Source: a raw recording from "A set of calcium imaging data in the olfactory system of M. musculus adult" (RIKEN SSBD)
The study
Two-photon GCaMP imaging in living adult mice, from sensory neurons in the nose to mitral/tufted cells in the olfactory bulb. The collection was made to compare activity during nasal airflow (natural breathing, artificial sniffing or continuous flow) and during odors at several dilutions.

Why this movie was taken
It is one full-field odor recording of many. The mouse is tracheotomized, with artificial sniffing (one cycle per 0.6 s, inferred). GCaMP3, brighter when calcium rises, is in mitral/tufted cells, probably their dendrites in glomeruli (inferred). Odor: fenchone 1:100 (dilution from the file name). Stimulus times are not recorded; onset at about 55 s is inferred from other trials' signal timing, and the end is unknown. Both panels show the same 509 x 509 µm field (1.99 µm per pixel). Left: gray fluorescence, fixed contrast. Right: dF/F against the 48-53 s mean, blurred: black no change, red +30%, yellow +80%, white +150% or more, blue -25%, cyan -50%. 88 frames, 0.429 s apart, 39.9-77.3 s of an 81 s recording; 3-frame running mean; no motion or bleaching correction. Single sniffs cannot be resolved; fast flicker or banding may be aliasing.

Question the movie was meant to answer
Does the calcium signal change around the odor presentation, and if so where, when and in which direction?

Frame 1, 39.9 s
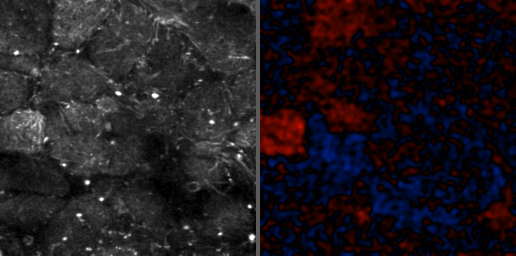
The field looks down on the glomerular layer of the olfactory bulb, where sensory axons expressing the same odorant receptor converge on one glomerulus and release glutamate onto the tufted dendrites of its mitral and tufted cells. GCaMP3 probably reports calcium in those dendrites: they pack into rounded, finely textured territories roughly 60-120 µm across, with brighter dendritic strands among them. The darker seams are probably vessels and unlabelled periglomerular cells. In other work, these cells fire spontaneously and some follow airflow, because sensory neurons respond to mechanical as well as chemical stimulation, although clean air alone drove only about a tenth of superficial tufted cells and no mitral cells in one artificial-inhalation study (PMC6597857). Local interneurons can inhibit them. Fenchone will test which glomeruli are driven above, or suppressed below, this ongoing activity.

About 15 s before the inferred odor onset, the network is already uneven. One compact, bright glomerulus at the field's edge has calcium about 12% above its own later 48-53 s reference, two others are 7-9% up, and an adjacent territory sits about 6% below its own. The same pattern appears at this moment in two repeat recordings of fenchone, so it is probably locked to the imposed sniffing rather than spontaneous; this first frame averages fewer scans, which lets a sniff-locked pattern show more strongly. The fine mottling elsewhere is within noise.

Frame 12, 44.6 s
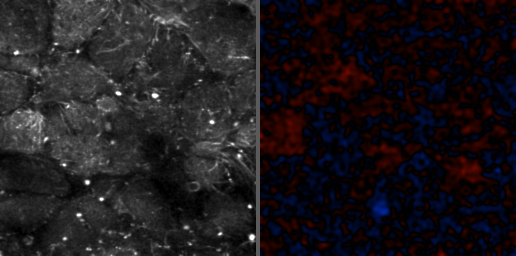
Before the inferred odor onset, the glomeruli keep fluctuating around modest calcium levels, with no coordinated response. The bright edge glomerulus falls within about a second from roughly 12% to 4% above its reference, then wavers between about 4 and 9% through 44.6 s. Its neighbours' dips fade over that first second, while the larger glomerulus nearby and the one below it rise by 6-8% around 43.3-43.8 s. Swings this quick and unit-specific do not look like slow drift or bleaching. They probably reflect changing sensory drive and local inhibition on mitral/tufted dendrites. The very first step is partly a sniff-locked pattern that the running mean smooths less at the start, and it repeats in two other fenchone recordings; the later changes repeat less well, so more of them are probably spontaneous.

One patch about 30-45 µm across, in the lower middle of the field, sits below reference from about 42.0 s onward, by roughly 12% at 44.2 s. It is smaller than most glomeruli here, so it may be part of one dendritic tuft. Because the reference comes later, the patch may simply be less active now than at 48-53 s, rather than actively inhibited.

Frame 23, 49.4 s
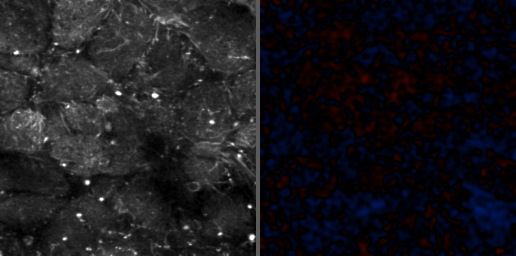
Before the inferred odor onset, mitral/tufted dendrites pass through one more weak, loosely shared rise and then settle. Around 45.9-46.8 s, calcium climbs by only about 4-5% in several glomeruli at once, including the larger upper-left one and a glomerulus on the opposite side. A dim lower-left glomerulus joins at 46.8 s and outlasts most of them, to 47.6 s. The bright edge glomerulus stays 4-7% raised through 47.6 s, then falls to about reference by 49.4 s. This partial overlap suggests weak shared drive, perhaps airflow-linked, with each receptor-specific unit weighting it differently. The pattern does not repeat reliably in two other fenchone recordings, which fits ongoing activity better than an event tied to the protocol.

The small low patch is back near reference by 45.5 s, so it was probably a brief dip rather than a steady offset from the later baseline. By 49.4 s, a lower-right territory dips about 4%. The overall quiet is partly built in, because this frame lies within the reference window.

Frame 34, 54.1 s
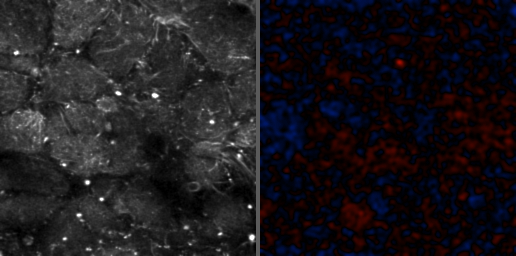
Mitral/tufted dendrites still show no odor-like response just before the inferred onset; calcium keeps wavering by roughly 5% around the reference in different glomeruli at different times. Two neighbouring glomeruli beside the bright edge glomerulus rise together by about 4% at 51.1 s, then sit slightly below reference by 51.9 s. The lower-right territory, low at 49.4 s, swings about 5% above reference at 51.9-52.4 s and is largely back by 53.2 s. That reversal suggests its dip was part of an ongoing fluctuation rather than lasting suppression.

At 54.1 s, the bright edge glomerulus is about 4% below reference, while a patch roughly 50-60 µm across in the lower field is about 6% up and a diffuse area at mid-right 3-4% up. Opposite signs in separate units argue against a uniform brightness shift and probably reflect uneven sensory drive and local inhibition, although sniff aliasing could contribute. These changes match earlier fluctuations in size, so they set the background a fenchone response must exceed.

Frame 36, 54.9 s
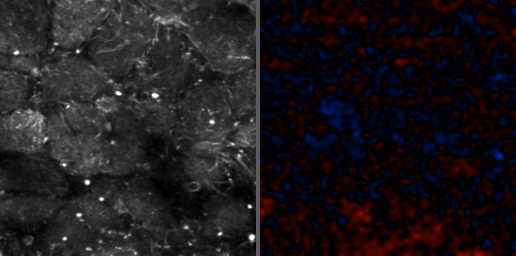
Mitral/tufted dendrites along the bottom of the field may be starting to respond as the inferred odor onset arrives. At 54.9 s a territory at the lower-left edge reaches about 9% above reference, and the bottom band rises about 4-6%. The lower-field patch that was weakly raised at 54.1 s does not strengthen: it stays near 6% from 54.1 to 54.9 s, so it still looks like a background swell. The bottom lines are scanned last in each frame, and the running mean borrows from the next scan, so a rise confined there is what the leading edge of a field-wide response would look like. A similar last-line rise appears at this frame in two repeat fenchone recordings, which favours an odor-timed event over chance; it says nothing about a true order of recruitment.

Meanwhile, the bright edge glomerulus returns to about reference by 54.5 s, while the upper part of a neighbouring territory sits about 5% below it. Local inhibition could cause this, but so could a loss of ongoing drive, and the change is within the earlier fluctuation range.

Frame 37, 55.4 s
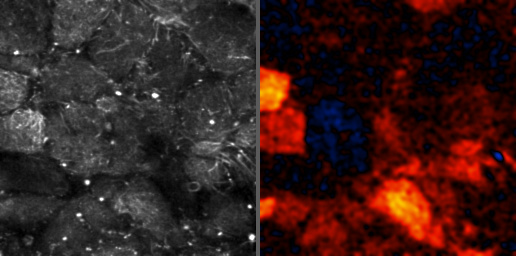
Fenchone has now most likely reached the nose: within one frame, mitral/tufted dendrites in a subset of glomeruli show calcium rises far above the earlier 5-10% fluctuations. The glomerulus just above the bright edge glomerulus and a large one in the lower middle of the field reach roughly 50% above reference, and about 65% in their brightest parts. The bright edge glomerulus and a mid-right pair rise about 20-30%, and a small unit at the lower-left edge about 45%. Two repeat fenchone recordings surge at the same frame with nearly the same map, so this is a stimulus-timed response rather than a chance swell. Sharp borders against quiet neighbours fit receptor-specific sensory input, with strength probably set by each receptor's affinity for fenchone. The running mean blurs onset by about a frame.

The patch that was slightly raised at 54.9 s lies beside the strong lower glomerulus and brightens to about 13% with it, so its own activity cannot be separated from the haze around that unit.

The territory next to the bright edge glomerulus stays only 2-4% below reference. Lateral inhibition or reduced input could contribute, but the dip began before the surge.

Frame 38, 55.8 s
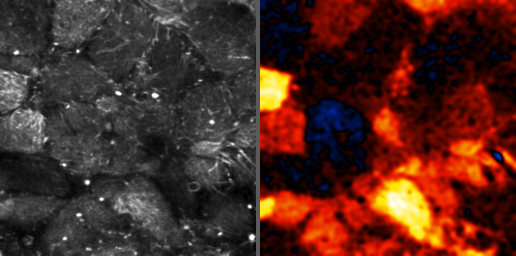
The fenchone response grows unevenly across mitral/tufted dendrites. The large lower glomerulus climbs to roughly 100% above reference, about 135% at its core, and the one above the bright edge glomerulus also reaches about 100%. Much of this climb is the three-frame running mean spreading a near-step rise: both units probably reached most of their calcium within about one frame of the odor's arrival.

Other units do lag. A small glomerulus beside the suppressed territory reaches about 45%, the beaded strip near it about 20%, and the large upper-left glomerulus lifts to 14%; they trail the first responders by about 0.4-0.5 s, and do so in two repeat recordings as well. Weaker drive needing a second sniff, or slower receptor recruitment, could explain the lag. The haze around the strong unit may include out-of-focus fluorescence.

The bright edge glomerulus barely gains, moving from 22% to 25%. A sustained rise would still be climbing in a running mean, so its excitation is probably already over, a burst lasting about one sniff.

The neighbouring territory stays within about 6% of reference without clearly deepening as excitation nearly doubles elsewhere, so this frame does not show inhibition scaling with the response.

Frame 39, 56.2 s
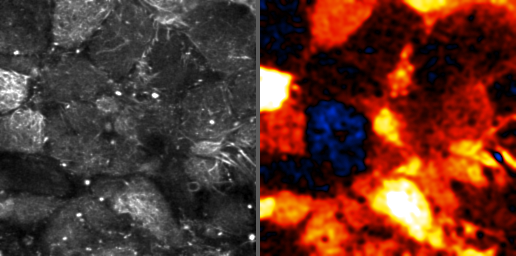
The weaker or later units are now catching up with the first fenchone responders. The glomerulus above the bright edge glomerulus and the core of the lower one reach at least 150% above reference, the top of the display scale, so their peaks can no longer be compared. The small central glomerulus roughly doubles to about 85%, a unit at the top margin reaches a similar level, and the large upper-left one climbs from 14% to about 40%. Delayed or weaker sensory drive, perhaps summing over sniffs, could explain this staggered growth.

Above the small glomerulus, a beaded strip strengthens to about 40%, more in its brightest spots. These are roughly cell-body sized, so they may be tufted cells beside a glomerulus, or dendrites cut in cross-section.

The bright edge glomerulus stays near 27%. The running mean spans about 1.3 s, so three nearly level frames are what one brief burst leaves behind; sustained excitation would have kept climbing over its first frames, as it does in the other responders.

The suppressed territory is slightly deeper, to 8% below reference in its upper part, and more continuous. The same early deepening, to 8-13%, appears in two repeat recordings, so it is probably odor-driven, through lateral inhibition or reduced sensory input, even though its size is close to the background fluctuation.

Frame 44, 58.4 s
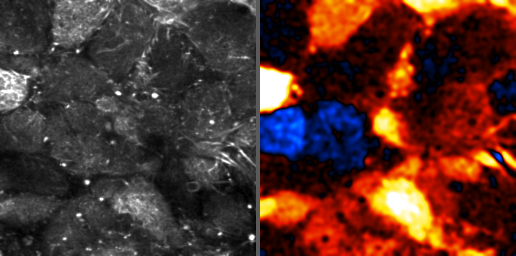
The bright edge glomerulus reverses its fenchone response, from excitation to suppression. Calcium in its mitral/tufted dendrites drops from about 27% above reference at 56.2 s to reference at 56.7 s and 10% below at 57.1 s, then eases to about 20% below by 58.4 s. Allowing for the running mean, the excitatory phase lasted only about 0.5 s, roughly one sniff. Two repeat recordings show the same reversal, slower or shallower.

Its outline persists while the strongly driven glomerulus above stays at the top of the scale, which argues against a focus shift. Periglomerular and short-axon cells recruited by active glomeruli could be silencing it. Reduced sensory drive is at least as plausible: in other work, suppressed mitral/tufted calcium nearly always accompanied suppressed glutamate input (PMC8059884). The territory beside it stays only about 6-12% low, so suppression is glomerulus-specific.

Elsewhere the response is diverging. The large upper-left glomerulus peaks near 55% at 56.7 s and is slightly lower by 58.4 s. One compact mid-right unit loses most of its excitation, from about 65% to 17%, while its partner falls only slightly. A bottom-left territory and the edges of the strong lower unit also fade. Loss this selective and this fast fits adaptation or inhibition specific to each unit.

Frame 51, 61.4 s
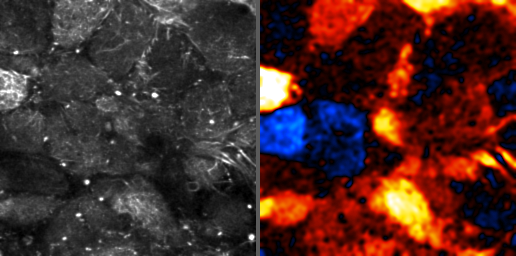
Fenchone-responsive glomeruli have passed their visible peak and are slowly losing calcium, while suppressed ones hold steady. The large upper-left unit slips from about 50% to 30% above reference, mostly after 60.1 s. The compact mid-right unit is already down to about 8%, nearly silent again, while its partner holds near 35%. The saturated core of the large lower glomerulus shrinks and drops just off the top of the scale. The small central unit fades modestly, and the strongest edge glomerulus stays almost saturated, so its decline could be hidden.

This unequal, seconds-long sag fits sensory adaptation and growing presynaptic or local inhibition. Bleaching adds little, because unresponsive territories stay within about 2% of their reference throughout.

The reversed edge glomerulus deepens slightly to about 25% low, and its neighbour stays about 13% low in its upper part and 6% in its lower part. Their persistence suggests that odor-driven inhibition, or withheld input, is still acting; it gives no sign that the odor has ended. A lower-right territory loses its faint early rise and returns to about reference.

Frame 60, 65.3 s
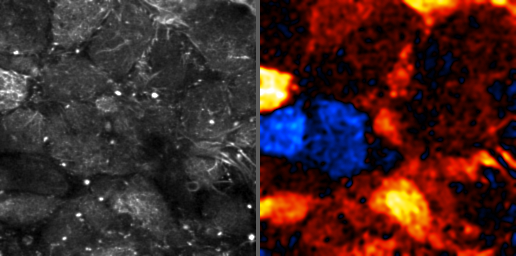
Excitation is now withdrawing from fenchone-responsive glomeruli in separate, fairly abrupt steps, while suppression persists. Calcium in the small central unit drifts from about 85% to 75% above reference, drops to roughly 55% between 63.1 and 64.0 s, and reaches about 45% by 65.3 s. The large upper-left unit holds near 35% through 64.0 s, then halves by 64.8 s. The strongest edge glomerulus finally leaves the top of the scale, to roughly 100-120%, so its decline is now visible.

The large lower unit, by contrast, keeps a core near 90-100%, and the lower-left edge unit barely changes. This argues against bleaching as the main cause and fits receptor-specific adaptation or inhibition. Falling odor concentration could also drop weakly driven units first.

The reversed glomerulus stays 25-30% low and its neighbour deepens slightly, to about 20%. Inhibition or reduced input has therefore not visibly relaxed, and the frames do not establish that the odor has ended.

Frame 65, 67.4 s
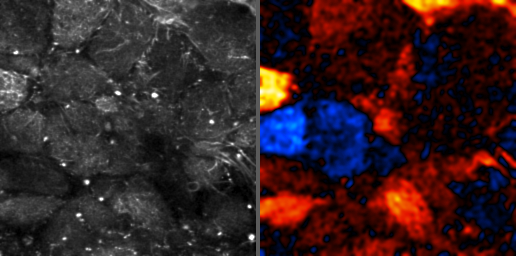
The last strong fenchone responders are now losing calcium too, while suppression holds and spreads slightly. The large lower glomerulus, which had resisted the earlier decline, falls by about half, from roughly 70% to 35% above reference on average, with its largest single-frame step between 67.0 and 67.4 s. Over that same step, the small bright unit at the lower-left edge drops from about 65% to 45%. The strongest edge glomerulus falls more gently, to about 90-100%, and the beaded strip weakens. The small central unit and large upper-left one, which stepped down earlier, change little.

The slow part of this loss fits glomerulus-specific adaptation and inhibition. The sharp last step in several units could instead be the start of odor removal: two repeat recordings also drop at this time. Because the lower units are scanned later in each frame and the mean blurs onset, they could appear to fall first without a real lead.

The reversed glomerulus stays about 25-30% low and its neighbour about 10-15%. A wedge beyond the neighbour now sits about 4-7% low, and the lower-right territory only 2-3%. Suppression is not relaxing as excitation fades, perhaps because of slow inhibition or still-reduced sensory input.

A quiet, dim lower-left territory, unmoved by the odor so far, lifts from about 2% to 8%.

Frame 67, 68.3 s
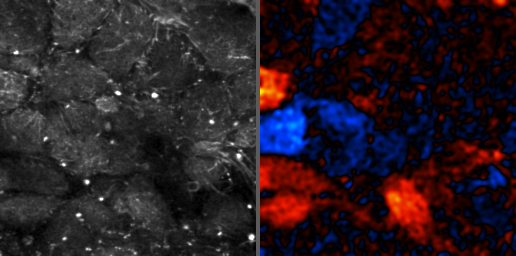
Fenchone excitation now collapses across several glomeruli together, mostly between 67.4 and 68.3 s. The strongest edge glomerulus falls to about 40% above reference on average; the small central unit, beaded strip and a responsive territory at the top margin nearly return to reference. Two repeat fenchone recordings drop within a few tenths of a second of the same time, about 12 s after the surge, so a scheduled end of the odor is the best explanation, although the end time is not recorded.

The large upper-left glomerulus swings from about 14% above to 6% below reference, too fast for bleaching; lingering inhibition or depressed sensory input could outlast its lost drive.

Two units move the other way as the odor probably ends. The dim lower-left territory, silent during the response, rises to about 15%, and the compact mid-right unit, which had adapted nearly to reference, climbs to about 11%. Both changes recur in the repeat recordings, and they look like weak OFF responses, perhaps release from inhibition; in other work about 2% of responding glomerular regions increased at odor offset (PMC3578271).

The large lower glomerulus holds near 30%, higher at its core. The reversed glomerulus stays 25-30% low, while its neighbour's suppression eases in the lower part only, so inhibition or withheld input has barely begun to relax.

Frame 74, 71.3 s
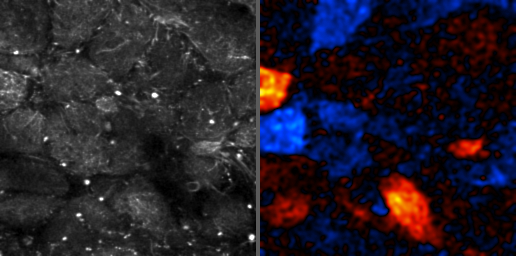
Three glomeruli gain calcium after the shared collapse, while weaker units keep losing it. The large lower glomerulus climbs from about 30% to 40-45% above reference, mostly between 69.6 and 70.0 s, and the strongest edge glomerulus recovers from 30% at 68.7 s to about 50%, more at their cores. The compact mid-right unit, nearly silent late in the odor, keeps rising to about 27%, so it was excited at onset, adapted, and is excited again now. All three rises recur at the same time in two repeat recordings, in one of which the large lower unit had fallen to only 10% before rising to about 45%. These are therefore probably responses to odor removal, through release from inhibition, recovery from adaptation, or receptors that respond best at a falling concentration; lingering fenchone could still drive sensitive receptors. A rise held for seconds is too slow for sniff aliasing.

Meanwhile, both lower-left territories fade to roughly 5-15%, so the dim one's lift was brief.

The large upper-left glomerulus sinks further, to about 15% below reference, making its reversal a sustained dip, and the territory at the top margin dips similarly before partly recovering. The first reversed glomerulus stays 25-30% low, while its neighbour wavers at about 5-12%. Opposite trends in separate units argue against bleaching and suggest each balances residual input and inhibition differently.

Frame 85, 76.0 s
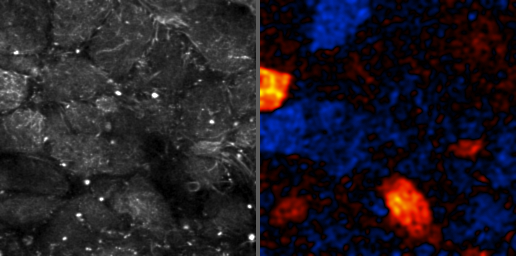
Suppression of the reversed edge glomerulus is finally lifting. Calcium in its mitral/tufted dendrites creeps from 25-30% to about 20% below reference by 75.2 s, then reaches roughly 15% below by 76.0 s, and its textured dendrites are visibly brighter. Bleaching cannot produce such a recovery.

The glomerulus just above it stays near 75-80% above reference, so strong activity in this neighbour is not enough to hold the suppression in place. Inhibition recruited by the wider set of responders may be decaying now that most have gone quiet; recovering sensory drive, or relief from receptor antagonism, would look the same.

The other suppressed units lag: the large upper-left glomerulus eases only slightly, to about 15% low, the territory beside the reversed glomerulus stays roughly 10% low, and a lower-right territory slips to a similar level.

Excitation persists in the most strongly driven units, but the large lower glomerulus slowly narrows and fades to about 60-65%, and the compact mid-right unit weakens. Lingering fenchone or prolonged dendritic activity could sustain them.

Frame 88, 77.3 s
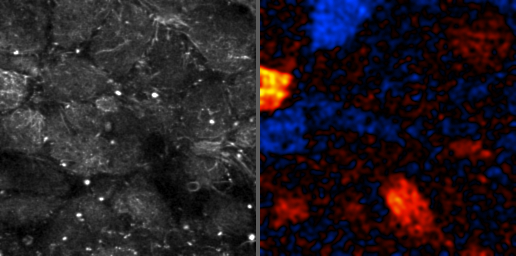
Suppression now lifts next to the reversed edge glomerulus. In the neighbouring territory, the lower, glomerulus-shaped part returns from about 7% below reference to reference by 76.9-77.3 s, leaving only an upper strip about 6% low. The lower-right territory also recovers by 77.3 s, and an upper-right one is raised by 5-7%, little more than it has been for several seconds. Relaxing inhibition or returning airflow-linked drive could explain these small changes, which lie within the pre-odor fluctuation range.

The reversed glomerulus stays about 11% low, so its recovery has paused. The large upper-left glomerulus has been flat near 14% low and reads about 18% low in the last frame. That step, like a simultaneous jump in the strongest edge glomerulus from 46% to 58%, also occurs in two repeat recordings; the final frame averages fewer scans, so both are probably sniff-locked rather than new trends. Opposite signs in separate units still favour local control over a field-wide return to baseline.

The large lower glomerulus fades to about 25-35%, and the compact mid-right unit to about 13%. Mitral/tufted dendrites therefore still carry both excitation and suppression about 22 s after the inferred onset and about 9 s after the shared drop; whether any fenchone remains is unknown.

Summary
Each glomerulus pools axons from sensory neurons sharing one odorant receptor, and GCaMP3 probably reports calcium in the mitral/tufted dendrites they drive, while local interneurons can inhibit this circuit. From 39.9 to about 54.5 s, glomeruli fluctuated by only about 5-10%. At 55.4 s, calcium surged in a subset, and by 56.2 s the strongest edge unit and the core of the large lower one reached at least 150% above reference; a second group lagged by about 0.4-0.5 s. The bright edge glomerulus gave a burst lasting about one sniff, then reversed to about 20% below reference by 58.4 s and 25% soon after, beside a neighbour 5-15% low. A compact mid-right unit adapted from 65% to under 10% by about 60 s. Excitation then declined at different rates until a shared drop at 67-68.3 s. After it, the large upper-left glomerulus went from excitation to suppression, while the two strongest units and the compact mid-right one rose again. At 77.3 s, the strongest edge unit was still nearly 60% up on average, the large lower one about 25% up, and the bright edge unit about 11% low.

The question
Yes: calcium changes strongly around the inferred odor onset, in both directions. Frames at 55.4-56.2 s show the surge in selected glomeruli; 56.7-58.4 s show one unit reversing into suppression; 67.4-71.3 s show the shared drop, late suppression and renewed rises. Changes respect glomerular borders, opposite signs coexist in adjacent units, and unresponsive territories stay within about 2%, so bleaching or a focus shift cannot explain them. Two repeat recordings, Fenchone_1 and Fenchone_3, show nearly the same map, onset, drop and late rises, so the events are tied to the stimulus, which probably lasted about 12 s. Attribution to fenchone itself is still partial, because stimulus times are not recorded and there is no air control. Single sniffs and saturated peaks cannot be read. Percentages are probably underestimates, since detector offset was not subtracted. Overall, the movie answers the question well for where and direction, and to within about half a second for timing.

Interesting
1. The bright edge glomerulus goes from a brief excitation to suppression beside the strongest responder. Recruited interneurons could override its input, or that input could itself fall; in other work, suppressed mitral/tufted calcium usually accompanied suppressed glutamate input (PMC8059884). The reversal is clear and repeats in two other recordings at different depths; its cause is not. Imaging glutamate or sensory axon calcium, and blocking GABA receptors locally, would separate these.

2. The large upper-left glomerulus was excited until about 67.8 s, 6% low by 68.3 s, and 14-18% low to the end. The same dip follows the drop in both repeats, so slow drift is unlikely. Lingering inhibition or depressed sensory input could outlast its drive. Recorded odor timing, longer recovery and paired axon imaging would test this.

3. The two strongest units and the compact mid-right one rise after the shared drop, and a lower-left territory silent during the odor rises briefly with it. Because this repeats in all three recordings, OFF responses, through release from inhibition or recovery from adaptation, are likely; residual fenchone reaching sensitive receptors could sustain the strong units. Confidence in the rises is high, in their cause low. Varying odor duration, with a photoionization detector, would distinguish these.

